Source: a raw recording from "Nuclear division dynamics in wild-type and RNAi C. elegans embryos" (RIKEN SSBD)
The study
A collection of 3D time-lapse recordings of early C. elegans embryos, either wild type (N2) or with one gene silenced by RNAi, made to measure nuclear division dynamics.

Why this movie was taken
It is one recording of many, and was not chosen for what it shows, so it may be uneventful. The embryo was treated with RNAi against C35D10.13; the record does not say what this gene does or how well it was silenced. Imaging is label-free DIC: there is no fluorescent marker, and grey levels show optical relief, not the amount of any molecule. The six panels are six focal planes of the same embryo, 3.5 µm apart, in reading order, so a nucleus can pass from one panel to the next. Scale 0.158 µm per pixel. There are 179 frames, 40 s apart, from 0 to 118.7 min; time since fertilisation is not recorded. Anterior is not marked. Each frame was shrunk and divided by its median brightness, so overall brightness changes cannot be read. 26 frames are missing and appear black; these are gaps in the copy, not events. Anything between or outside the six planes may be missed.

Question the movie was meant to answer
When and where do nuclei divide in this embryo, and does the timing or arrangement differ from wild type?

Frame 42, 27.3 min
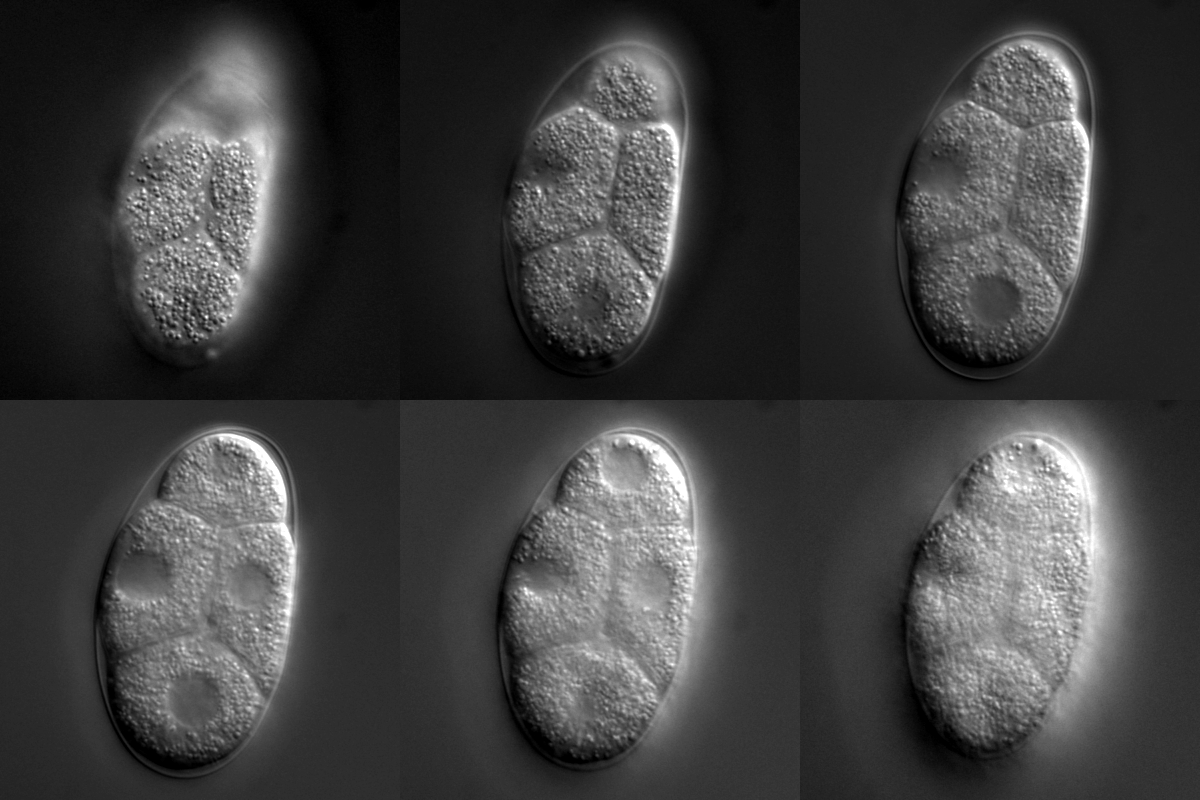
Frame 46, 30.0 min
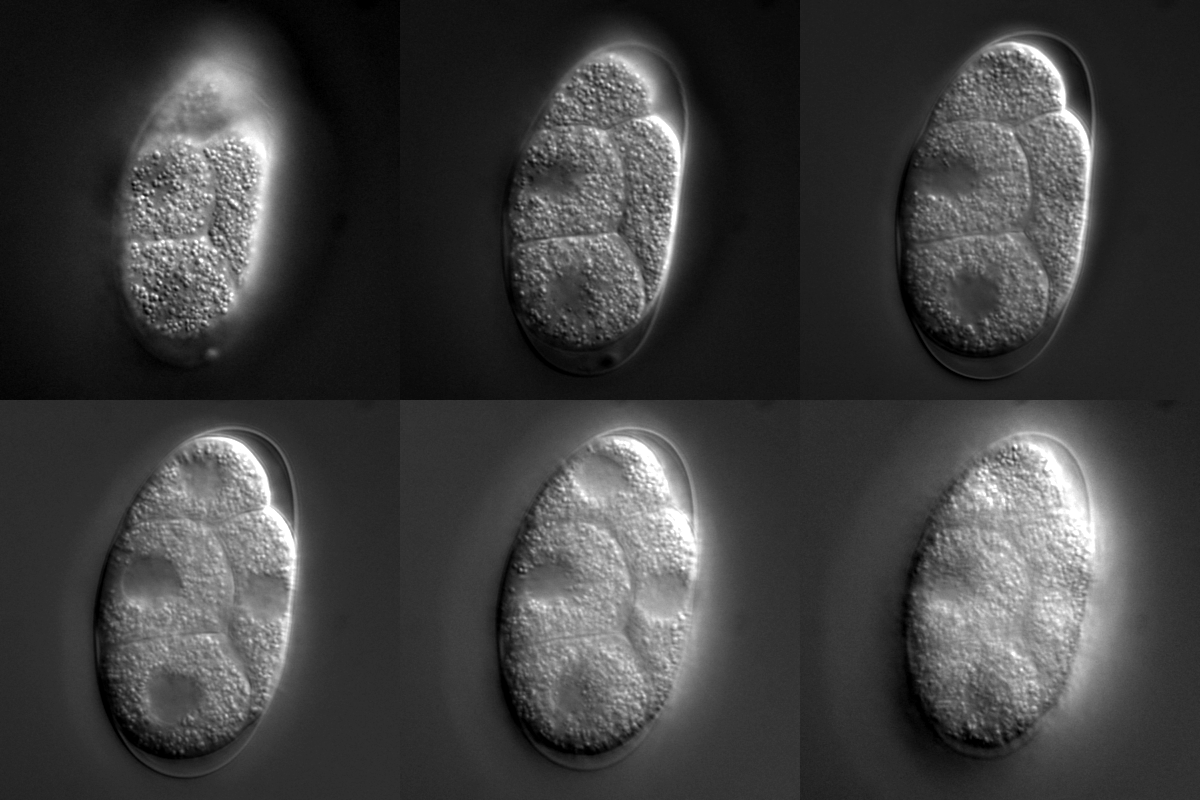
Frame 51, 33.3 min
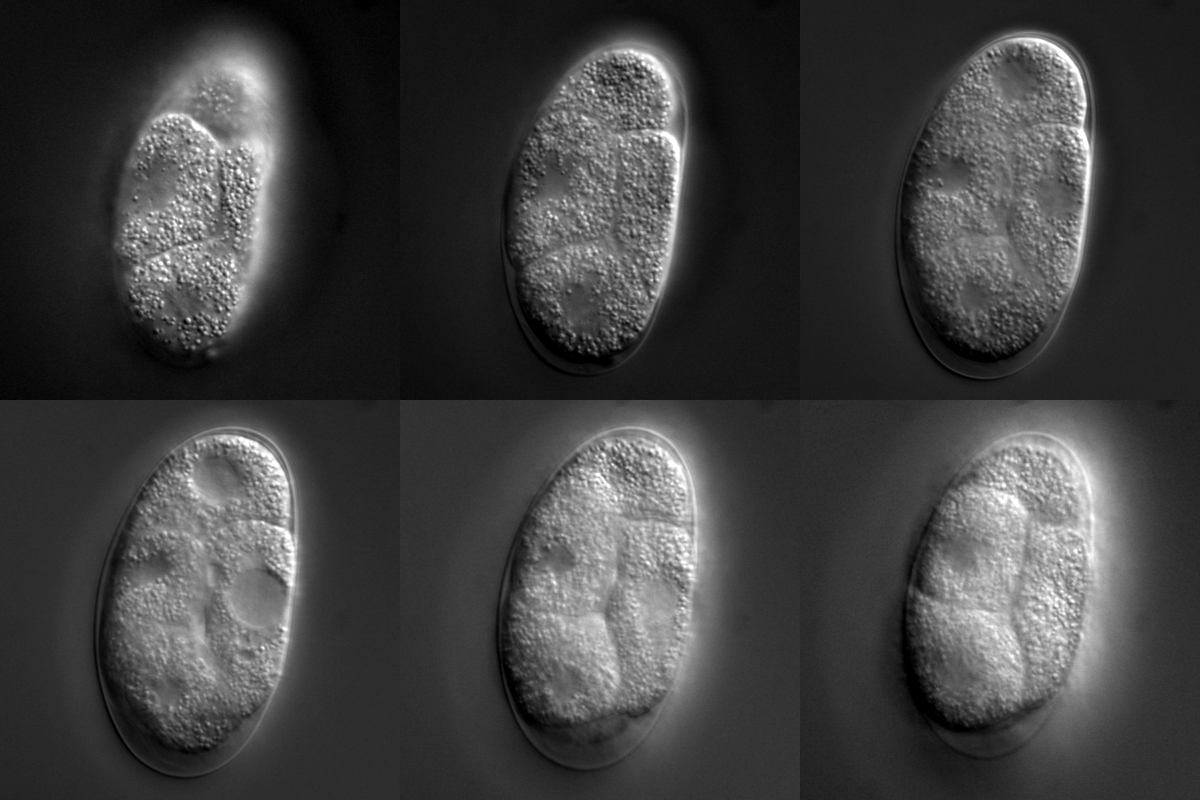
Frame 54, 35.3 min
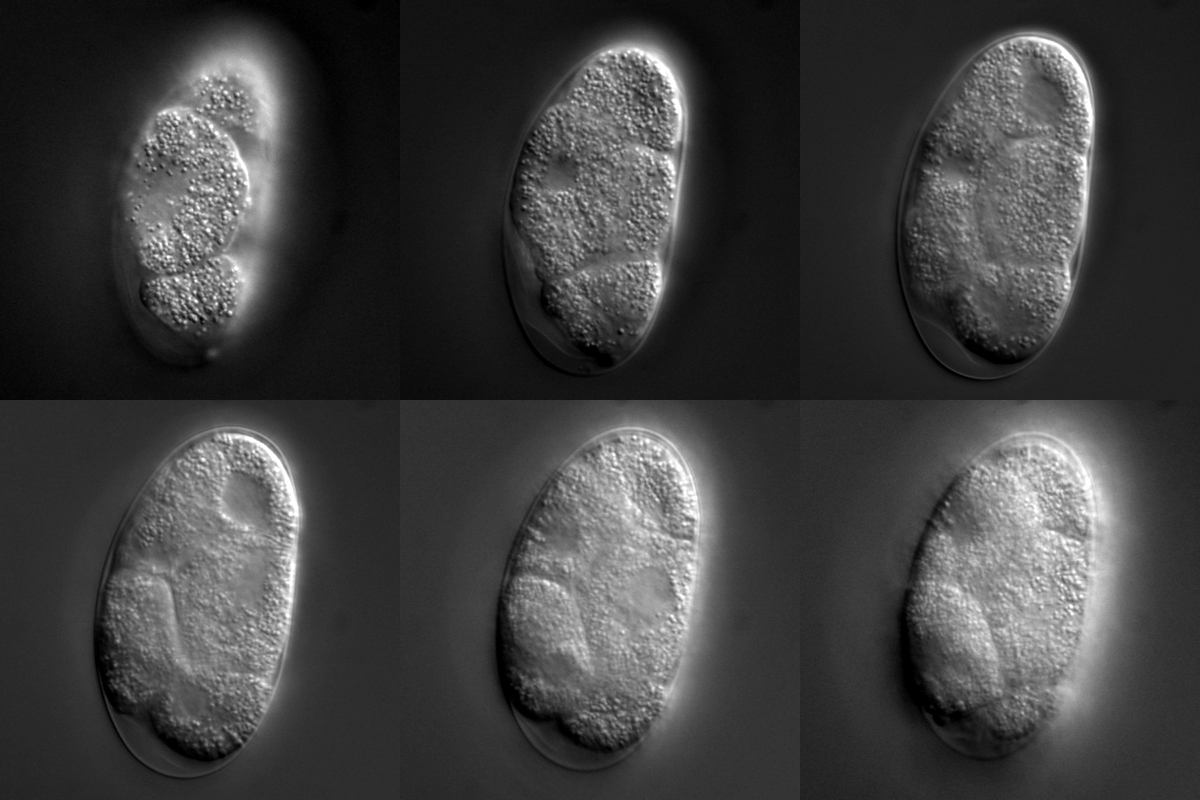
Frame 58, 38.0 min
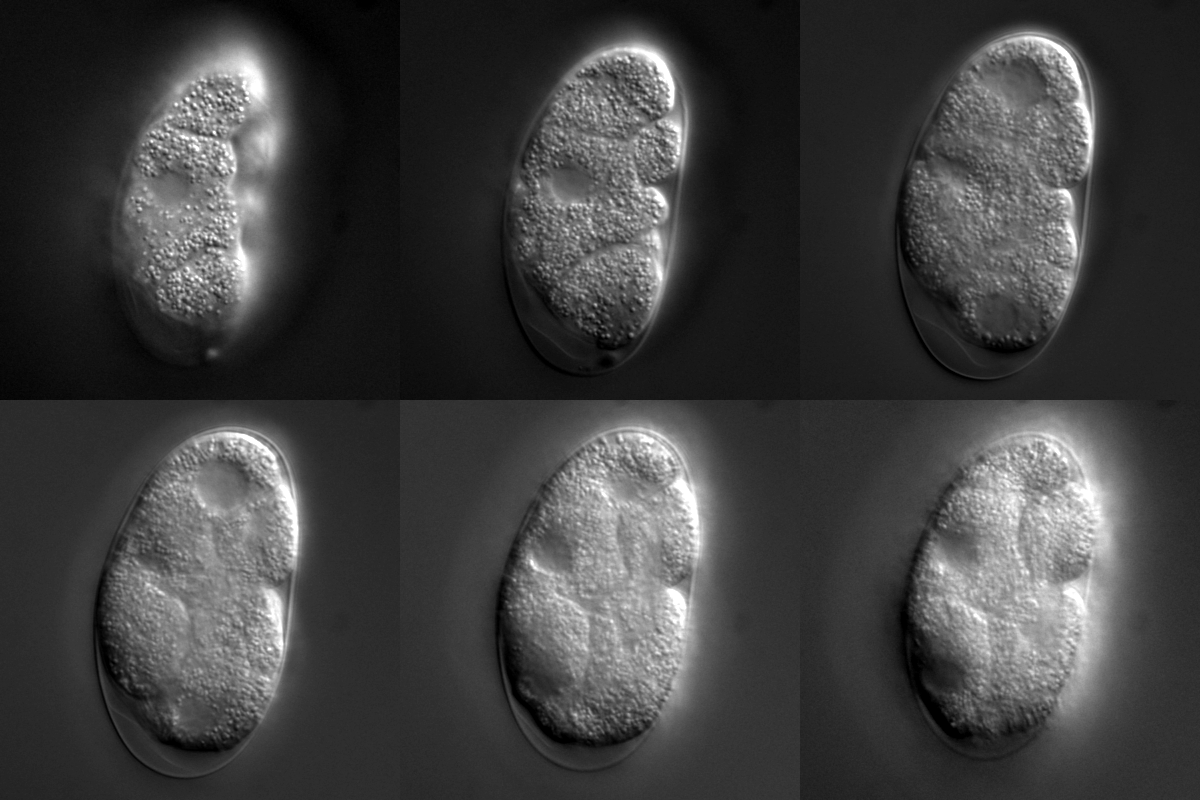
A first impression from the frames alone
Late-interphase nuclei stay large in much smaller cells, so part of the reported nuclear shrinkage may be cell-cycle phase. The summary compares 27.3 with 118.7 min and concludes that nuclei shrink as cells divide. At 103.4-104.7 min, however, surface nuclei are visibly larger than at 118.7 min. They look not far below four-cell nuclei in width, although they fill much more of their cells. The 118.7 min nuclei belong to cells that divided only minutes earlier. C before its division and the long-lived presumed E nuclei also look large for their neighbourhood. Nuclei are known to grow by import after mitosis, so longer interphases may partly offset smaller cells. This is an inference from apparent widths in single planes.

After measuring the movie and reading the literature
Early worm nuclei are largest just before division
In one gene-silenced and two untreated worm embryos, each of 14 followed nuclei looked wider late in its cycle than early, although focus drift and swelling just before division could explain part of this, and nuclei still became clearly smaller from one cell generation to the next.

First, what was not tested: no nucleus was aligned to its own logged furrow, cell volumes were not measured, and nuclear import cannot be blocked in an archived movie. The idea that longer interphases offset smaller cells is therefore open.

Cells of a cleaving worm embryo halve at each division and their nuclei become smaller. I read nuclear widths by eye on gridded crops, because automated fitting was unreliable. In 14 of 14 nuclei followed within one generation, the last accepted reading was larger than the first: 8 in the RNAi embryo and 6 in two wild types. In the RNAi embryo 16-AB nuclei averaged 5.85 µm at 82-88 min and 6.47 µm at 103-108 min; 32-AB nuclei at 118.7 min averaged 5.11 µm. The contrast the reader saw is real, about two-fold in volume, and it is not caused by the RNAi.

The growth is not steady. Two 16-AB nuclei followed throughout were flat between 88 and 94.7 min and rose mainly in the last minutes before their outlines dissolved. Without those last readings the volume rise is 1.16, not 1.35. A clean automated track was flat, two other 16-AB nuclei seen late were flat, and neither of two young 32-AB nuclei grew over five minutes. One wild-type nucleus wavered (5.4, 5.1, 6.5, 5.8 µm); restoring its omitted readings lowers that embryo's growth from 1.37 to about 1.26.

The raw format could produce part of this. Planes are 3.5 µm apart, and in the two main cells the nuclear cap in the upper plane fades as the lower section widens, as sinking toward the lower plane would give. I chose the frames and read them unblinded. Brightness normalisation and black frames should not matter.

The finding is also overstated. Late 16-AB nuclei have 2.2-2.6 times less volume than four-cell nuclei; two of the largest clear areas at 104.7-107 min are cells entering mitosis; and 27.3 vs 118.7 min compares two early-to-mid interphases, so most of that 4.5-fold drop stands.

The generation step is known. PMC4309120 reports nuclear volume scaling as cell volume to the 0.63, predicting 1.55 per division; I find 1.51, 1.33 and 1.51. Interphase nuclear expansion is established in one- to two-cell worm embryos (PMC9296133). What is left is a modest early-to-late difference at later stages. A fine z-series with a nuclear-envelope marker, aligned to envelope reformation, would settle it.

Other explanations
Focal-plane sampling: sections 3.5 µm apart can understate a 6-µm nucleus by up to about 20% in diameter, and in the two main 16-AB cells the nuclear cap in plane 1 fades as the plane-2 section widens, as movement toward the centre of plane 2 would give. Against: large, early nuclei (AB, four-cell, 4-AB), less sensitive to this, also enlarge. Contributes 60%; sole cause of the 16-AB growth 20%.

Late swelling or mitotic clearing counted as interphase: for, the rise is concentrated in the last minutes and two cited areas were already losing their outline. Contributes 65%; explains all 16-AB growth 20%.

Reader bias: unblinded readings, and three readings of one wild-type nucleus omitted from the first means. Contributes 30%; sole cause 8%.

Cell size alone, no phase effect: against, 14 of 14 nuclei were larger late without cell division. 10%.

Phase alone, no shrinkage between generations: against, early 16-AB vs 32-AB differ 1.51-fold and late four-cell vs late 16-AB 2.6-fold. 2%.

RNAi effect: against, both measured wild types show it. 3%.

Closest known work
NEAREST, PMC4309120 (opened): DIC of wild-type C. elegans; nuclear volume scales as cell volume^0.63, so nuclei fill more of smaller cells. Radii for AB generations 2, 5, 6 (4.32, 2.87, 2.35 µm) give 8.6, 5.7, 4.7 µm, close to mine. It also reports intermitotic phase lengthening in smaller cells. Left as new: only a same-nucleus early-versus-late comparison in 4-AB to 16-AB cells; the passages read give no cycle time for the radii.

PMC9296133 (passages): one- to two-cell C. elegans nuclei expand in interphase, dependent on import, pores and membrane supply. Same process, earlier stage.

PMC4913252 (opened): mouse embryo nuclei scale down and the nuclear fraction of the cell rises; nuclei quickly reach a stable size for most of interphase. The flat mid-interphase stretch here may resemble that.

PMC5473868 (passages): says interphase nuclei shrink in C. elegans embryogenesis.

PMC13448692 (opened by search terms): no nuclear-size measurement matched.

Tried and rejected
Automated disc fits to DIC texture hit search limits, chose off-centre planes or jumped to neighbours, and were rejected as the main measure; where one 16-AB track looked clean it was flat, which counts against steady growth. Sphere fits from two planes, furrow alignment in the wild types and cell volumes were not done. Black frames were excluded. A title saying nuclei 'keep growing through each interphase' was withdrawn because the readings do not show steady growth.

